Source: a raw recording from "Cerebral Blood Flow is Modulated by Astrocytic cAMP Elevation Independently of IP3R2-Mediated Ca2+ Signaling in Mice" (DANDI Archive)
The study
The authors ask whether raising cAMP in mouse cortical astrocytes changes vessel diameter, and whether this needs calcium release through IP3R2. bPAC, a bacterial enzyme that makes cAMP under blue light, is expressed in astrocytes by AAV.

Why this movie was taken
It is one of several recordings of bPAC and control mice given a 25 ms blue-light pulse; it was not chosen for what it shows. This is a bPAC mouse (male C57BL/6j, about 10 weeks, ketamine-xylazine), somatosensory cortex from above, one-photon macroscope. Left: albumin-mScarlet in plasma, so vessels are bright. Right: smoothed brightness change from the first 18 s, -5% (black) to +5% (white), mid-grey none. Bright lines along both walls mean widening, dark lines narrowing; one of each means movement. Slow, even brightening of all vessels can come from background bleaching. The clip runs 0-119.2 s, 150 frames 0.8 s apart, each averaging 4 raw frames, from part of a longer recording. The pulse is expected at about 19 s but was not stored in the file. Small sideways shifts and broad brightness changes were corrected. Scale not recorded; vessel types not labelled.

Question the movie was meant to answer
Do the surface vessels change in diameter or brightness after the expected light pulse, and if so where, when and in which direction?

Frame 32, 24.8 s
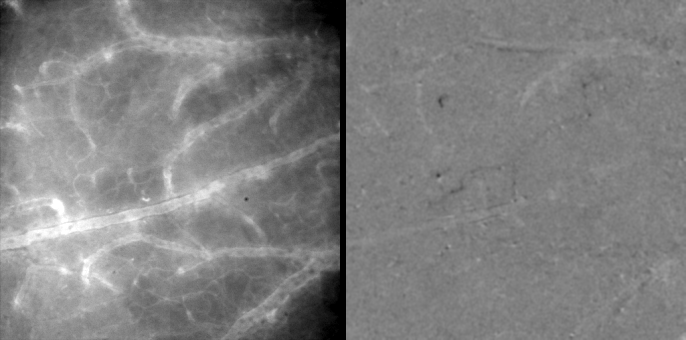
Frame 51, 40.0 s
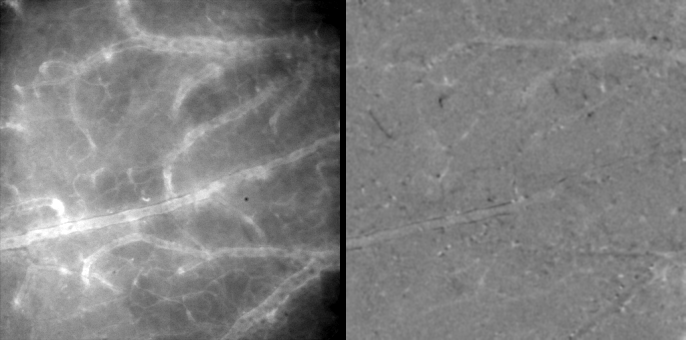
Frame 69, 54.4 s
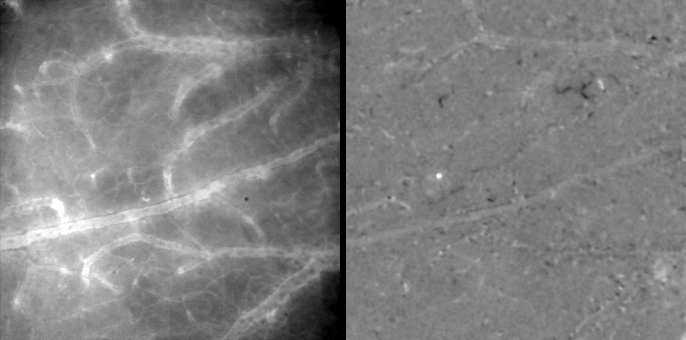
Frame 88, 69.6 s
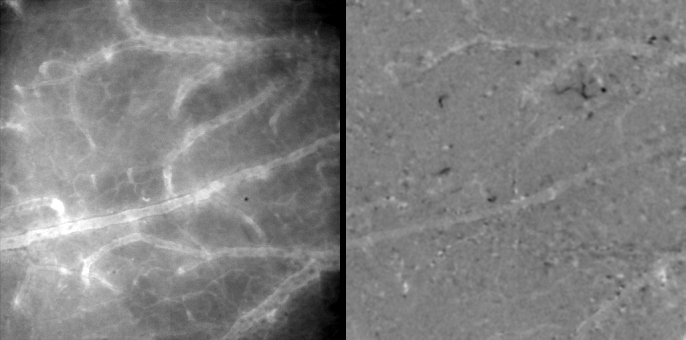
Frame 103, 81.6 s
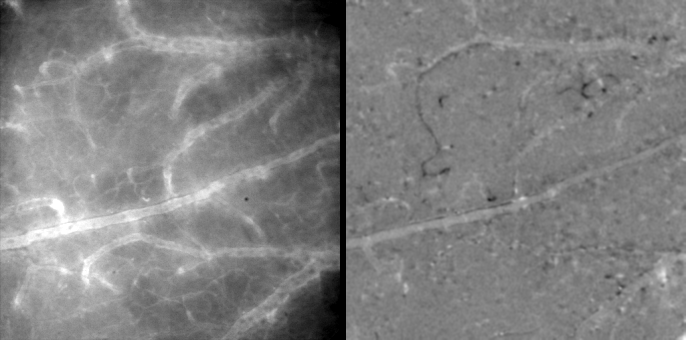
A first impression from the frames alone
The long-lasting dark capillary cluster reuses a site that had already gone dark before the expected pulse. The hook-shaped core and neighbouring dot that darken at 16.8 s lie at the same place as the core and dot of the cluster that darkens strongly from about 51 s. Fainter darkening recurs there around 20-27 s and 44 s, and the core half recovers near 100 s. The notes treated the early patch and the later cluster separately. Inference: this is a recurrent stall or slow-flow hot spot, tipping from brief episodes into a prolonged one while its side arms keep exchanging contents. Most reported capillary stalls are short, so progression at one junction would be worth documenting.

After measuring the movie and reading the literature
Capillary branch blinks dark, then stays dark
In one mouse, one tiny branching brain vessel lost its plasma glow for under about two seconds, recovered, dimmed partly for nearly half a minute, and then stayed mostly dark for about 70 seconds, which fits the known tendency of certain capillaries to have flow trouble repeatedly.

Three things the claim needs are missing or went against it. Blood flow cannot be seen in a plasma-brightness movie, so 'stall' is untested. The light-pulse time is not stored. And an early blink does not forecast lasting darkness in general: of 8 sites in this movie with an early one-frame dark transient, 2 ended dark and both belong to this one cluster; in the two quiet movies the count is 0 of 11. What follows concerns 1 cluster in 1 of 6 movies.

That the late dark branch had already gone dark once is right. At 16.8 s the thin bright branch disappears, returning within one to two 0.8-s frames. The pattern matches the late one (r=0.87 against a shifted maximum of 0.42), also in the left panel with a baseline that excludes the event (0.72; at most 0.07 in the six frames before; 0.40 at best among random positions). Residual movement is at most 0.04 px. Averaging four raw frames hides the true length and depth of the blink; it could be as short as one raw frame. The clip is an excerpt, so earlier blinks and the final outcome are unknown.

The sequence differs from the first reader's. The branch is back to baseline contrast at 18.4-20.8 s, while the neighbouring arc is dark. From about 22 s the core is partly dim and fluctuating; by 48-50 s the node is nearly normal but the hook is not. At 50.4-51.2 s the core drops and stays dark. The dot brightens at 37-50 s and is lost about five seconds after the core. Near 100 s the left arm refills fully and the core partly, then both dim.

Most likely, blood cells displaced labelled plasma, briefly at first and later in a stalled or very slow branch (inference). A branch still flowing with mainly red cells is the main rival: its arms change independently and a nearby segment brightens. Cell type, cause and any link between first and last events are untested. Another small site also stepped dark at 16-17 s, so a shared disturbance is possible. Nothing separates bPAC from control.

Recurrence in the same capillaries is established: PMC10495839 reports a subset that stalls repeatedly, with most stalls under 8 s; PMC12340613 agrees, with some lasting minutes; a review extends it to weeks. The record does not mention stalls and the source paper could not be found. What may be new is only the stepwise course at one branch, and one case cannot show that steps matter.

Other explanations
1. Red-cell-rich, plasma-skimmed but flowing branch (about 24%). For: independent arms, partial dimness, a neighbouring segment brightening 1-2% as the branch darkens. Against: contrast largely lost for about 70 s. 2. Narrowing or collapse of the lumen (about 7%). For: would dim the line. Against: recovery within one or two frames. 3. Movement, focus, averaging or processing artefact (about 2-4%). Each frame averages 4 raw frames (0.8 s), so the length and true depth of the first event are unresolved: it could be one raw frame (about 0.2 s). Smoothing spreads edges of the map. The display baseline (first 18 s) includes the event, slightly weakening it. None of these makes a branch-shaped loss in the left panel with an event-free baseline. The broad brightness correction acts on larger scales (inference). The clip is an excerpt (raw frames 231-830 of 1600), so earlier blinks and the final outcome are unseen. 4. Chance re-use: 6 of 8 early-transient sites in this movie did not end dark, and the other 2 are parts of this same cluster; 10 of 12 transient sites recurred, some probably by edge jitter. 5. Light pulse: the first event precedes the expected time by about 2 s; the partial dimming and lasting loss follow it. Another site (94,100) stepped dark at frames 21-22 and stayed dark, so a shared disturbance is possible.

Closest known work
Nearest: PMC10495839 (opened at passages), Bessel-beam two-photon imaging: 'a subset of capillaries repeatedly stalled' and most stalls lasted <8 s, with a minority longer. Same: recurrence in one vessel, short and long events. Differs: red-cell shadows were seen directly. Left as new: only the ordered course at one branch (blink, full recovery, partial dimming, lasting loss) with arms and dot on different clocks; I did not find this in the passages read, and the whole papers were not read.
PMC12340613 (opened at passages): stalls repeat in the same capillaries, most last one time point, some minutes; oxygen falls. Differs: point oxygen and flux measurements.
PMC13334891 (opened at passages): review; previously stalled capillaries are more prone to stall again over weeks. Differs: timescale.
PMC8962364 (opened by keyword, no match): abstract reports leukocyte-related stalling after pericyte loss; possible cause only.
PMC10487464 (abstract only): related optogenetic astrocyte study; abstract does not mention stalls.

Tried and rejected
Movement or focus: rejected. Different vessels early and late: rejected. Smoothing or event-contaminated baseline as the source: rejected. General rule that a blink forecasts lasting loss: not supported; in the main movie 2 of 12 late-dark sites had an earlier clean transient, both in this cluster; only 1 of 4 abruptly darkening sites (the dot) had one, and the detector did not class the core as abrupt because it was already partly dim. Cross-animal rates: not used, three movies flooded by movement. Link to the light pulse: untestable.

